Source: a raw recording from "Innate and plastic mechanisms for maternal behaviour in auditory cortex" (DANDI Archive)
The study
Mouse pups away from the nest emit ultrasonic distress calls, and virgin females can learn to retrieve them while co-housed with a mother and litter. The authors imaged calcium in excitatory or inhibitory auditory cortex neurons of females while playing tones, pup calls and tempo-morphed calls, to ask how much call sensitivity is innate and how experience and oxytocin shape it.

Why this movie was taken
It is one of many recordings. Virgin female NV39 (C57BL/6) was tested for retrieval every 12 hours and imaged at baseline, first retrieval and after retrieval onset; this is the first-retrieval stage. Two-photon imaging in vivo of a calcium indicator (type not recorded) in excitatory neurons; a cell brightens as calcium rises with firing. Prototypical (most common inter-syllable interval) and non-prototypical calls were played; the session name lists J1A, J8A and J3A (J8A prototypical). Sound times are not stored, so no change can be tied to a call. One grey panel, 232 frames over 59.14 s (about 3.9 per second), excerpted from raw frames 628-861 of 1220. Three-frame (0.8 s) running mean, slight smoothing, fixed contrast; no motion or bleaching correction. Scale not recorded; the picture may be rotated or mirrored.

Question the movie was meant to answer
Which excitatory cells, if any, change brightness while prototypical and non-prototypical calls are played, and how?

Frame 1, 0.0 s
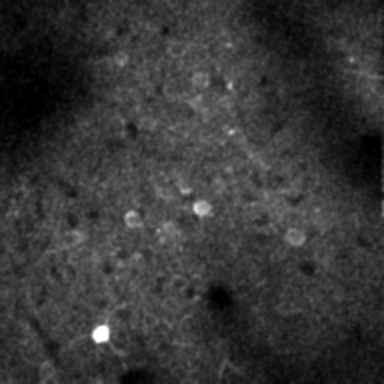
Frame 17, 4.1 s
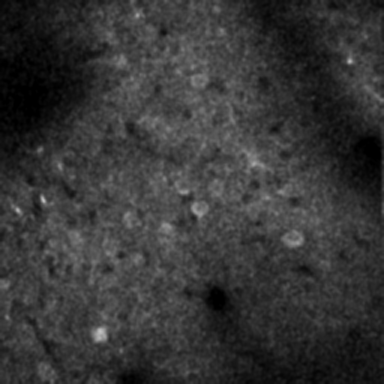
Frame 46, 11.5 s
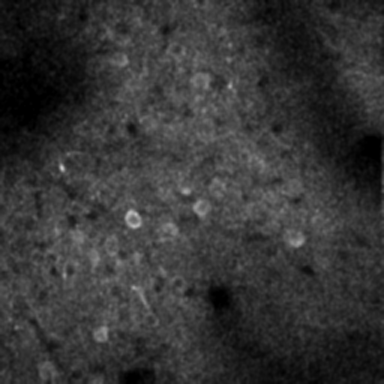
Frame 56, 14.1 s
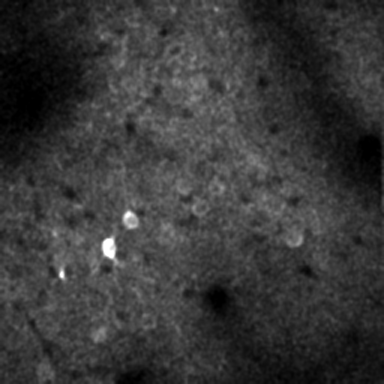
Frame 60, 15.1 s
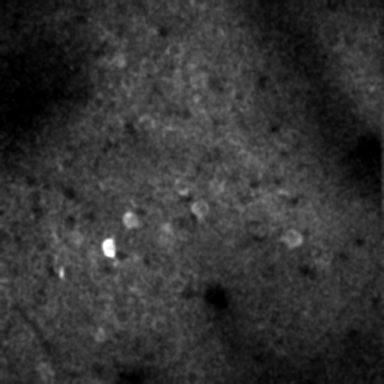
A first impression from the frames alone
Three neurons co-activate in changing combinations and orders. Frames: the upper and lower neurons are both raised at 0.0 s (the upper ring is gone by 1.5 s, which the notes did not link). They rise together again at 11.5-12, 33 and 36 s. The neighbour saturates about 2 s after the upper neuron at 14.1 s, joins the lower neuron at 42.2 s and joins the upper neuron at 57.3 s. At 48.9 s the upper neuron saturates first; the lower one follows about 1.3 s later and the neighbour stays faint. Inference: the cells may belong to overlapping assemblies driven by different inputs, perhaps different call tempos; a fixed chain or uniform drive fits poorly. The number of events is small and sounds are unlogged.

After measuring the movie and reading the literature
Three sound-area neurons brighten in changing combinations
In the hearing cortex of a female mouse during pup-call playback, three nerve cells brightened in changing combinations over one minute; only one pair did so together more often than chance with fair confidence, and nothing links the combinations to particular calls.

The test the tempo idea needs, alignment to the calls, cannot be run: sound times are not stored. The test the group idea needs, coincidence above chance, came out against N.

The transients the reader described are real. With one fixed onset rule this minute has 7 onset groups: 5 shared and only 1 with all three cells. U and L start together at 11.8 s; N follows at 13.8 s; L and N rise at 42.0 s; U precedes L by 1.3 s at 48.6 s; N and U rise at 56.3-56.8 s. A looser rule gives 9 groups, 7 shared. Nothing can be said of a shared onset at time zero, where U is already falling.

Are these more than chance? For U and L, probably: 3 of 4 U onsets (looser, 4 of 5) have a partner, which no shift reproduced. For U-N (2 of 4, p=0.156) and N-L (2 of 4, p=0.229), no. The graded correlation for U-N (0.33, p=0.01) depends on the 56 s event: without it 0.11, p=0.17. U-L weakens too when the 35-38 s event is dropped (0.22, p=0.095). Because the cells were chosen for seeming to co-activate, these values flatter the claim.

The same cells in the prototypical-call recording again combine variably: 11 onset groups, 3 shared, 8 single-cell. U-L pair at 3 of 6 (p=0.078). All graded correlations there (0.41-0.45) lean on one event at 34 s; without it none is below p=0.05. In the tempo-morph recording U and L share one event and N is out of plane.

The averaging and excerpting matter. The three-frame mean (0.8 s) hides delays below about half a second and widens coincidences, but a shift null carries the same smoothing. Clipping hides peak height. The clip is about one fifth of the recording, chosen by others, and yields 4-5 onsets per cell. None of this, nor drift or background, could create the separate transients.

Nor is the trio distinctive: seventh of 165 triples here, and coactive pairs occur in all six movies, 4-19% of pairs (where 1% is expected and event-sparse traces inflate the rate).

I conclude: partly correlated, mostly private activity, with U-L sharing some drive. The cause is untested; in the two other NV39 movies L's rises track image movement at r about 0.4, so arousal is a fair rival. Overlapping ensembles in auditory cortex are established, as are differing ensembles for one sound. The source paper could not be opened. Real but ordinary, and too few events.

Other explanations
1. Independent firing. For N with either partner: not excluded (all four U-N and all four N-L count tests in the two full movies p>=0.14); about 40%. For U-L: about 15%.
2. Overlapping assemblies selected by call tempo (the reader's inference), about 10%. The needed test, alignment to the call log, cannot be run: sound times are not stored. Against: changing combinations also occur with prototypical calls only, though several different prototypes may have been played. A rhythm in field-wide onsets that could stand in for a call schedule was not found (10 peaks, p=0.994).
3. Arousal or movement events as the source of shared rises, about 30%. For: L's rises follow image-motion speed in rec_15980983 (r=0.41) and rec_15980988 (0.40). Against: main clip U -0.01, N -0.22, L 0.16. No behavioural record here.
4. Motion, plane change, optical spill, under 5%. Against: separated ring-shaped somata, partial correlations. Weakly for: displaced regions at (+18,+18) follow L (0.58) and N (0.36), read as their own processes.
5. Fixed chain, under 5%: U-to-L delay is 0, 0 and 1.3 s in the three U-L onset groups of the main clip (stricter rule), and L leads U by 0.5 s at 27 s in rec_15980983. Delays under about 0.5 s are not resolvable.
6. One common signal for all three, under 5%: PC1 is 55% and 62%; only 1 of 7 groups holds all three.

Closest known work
Nearest: PMC6017807 (opened at passages): coordinated ensembles in rat primary auditory cortex, about 23% of neurons in several ensembles, about 72% of ensembles matching between spontaneous and evoked activity. Same idea of overlapping groups; differs in spikes at 10 ms, anaesthesia, many neurons. Nothing is left as new except this mouse and setting (pup calls, first retrieval), for three cells.
PMC12685297 (opened at passages): repeats of one sound activate differing ensembles in mouse auditory cortex; tones with known times, holography.
PMC9534770 (opened at passages): evoked and ongoing assemblies distinct in awake auditory cortex; stimulus-aligned.
PMC8376248 (opened at passages): under 20% of neurons shared between stable ensembles; visual cortex.
PMC5830453 (opened at passages): pup-call-tagged neurons respond more than neighbours; no coactivation analysis in the passages read.
PMC8387235 (opened at passages): same dataset's research field, auditory cortex during co-housing; no pairwise analysis in the passages read.

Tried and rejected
My first version claimed a replicated co-active set of three; rejected because fixed-rule counts do not support U-N or N-L, and the replication rests largely on one event. Also rejected: motion or neuropil as the cause; slow shared epochs as the whole cause of U-L; a regular stimulus rhythm (p=0.994); N in rec_15980988 (not in plane; its 0.32 bump at 19 s is not counted); peak-height order (clipping). Not possible: the 1220-frame test, spike deconvolution against unaveraged data, and alignment to calls.

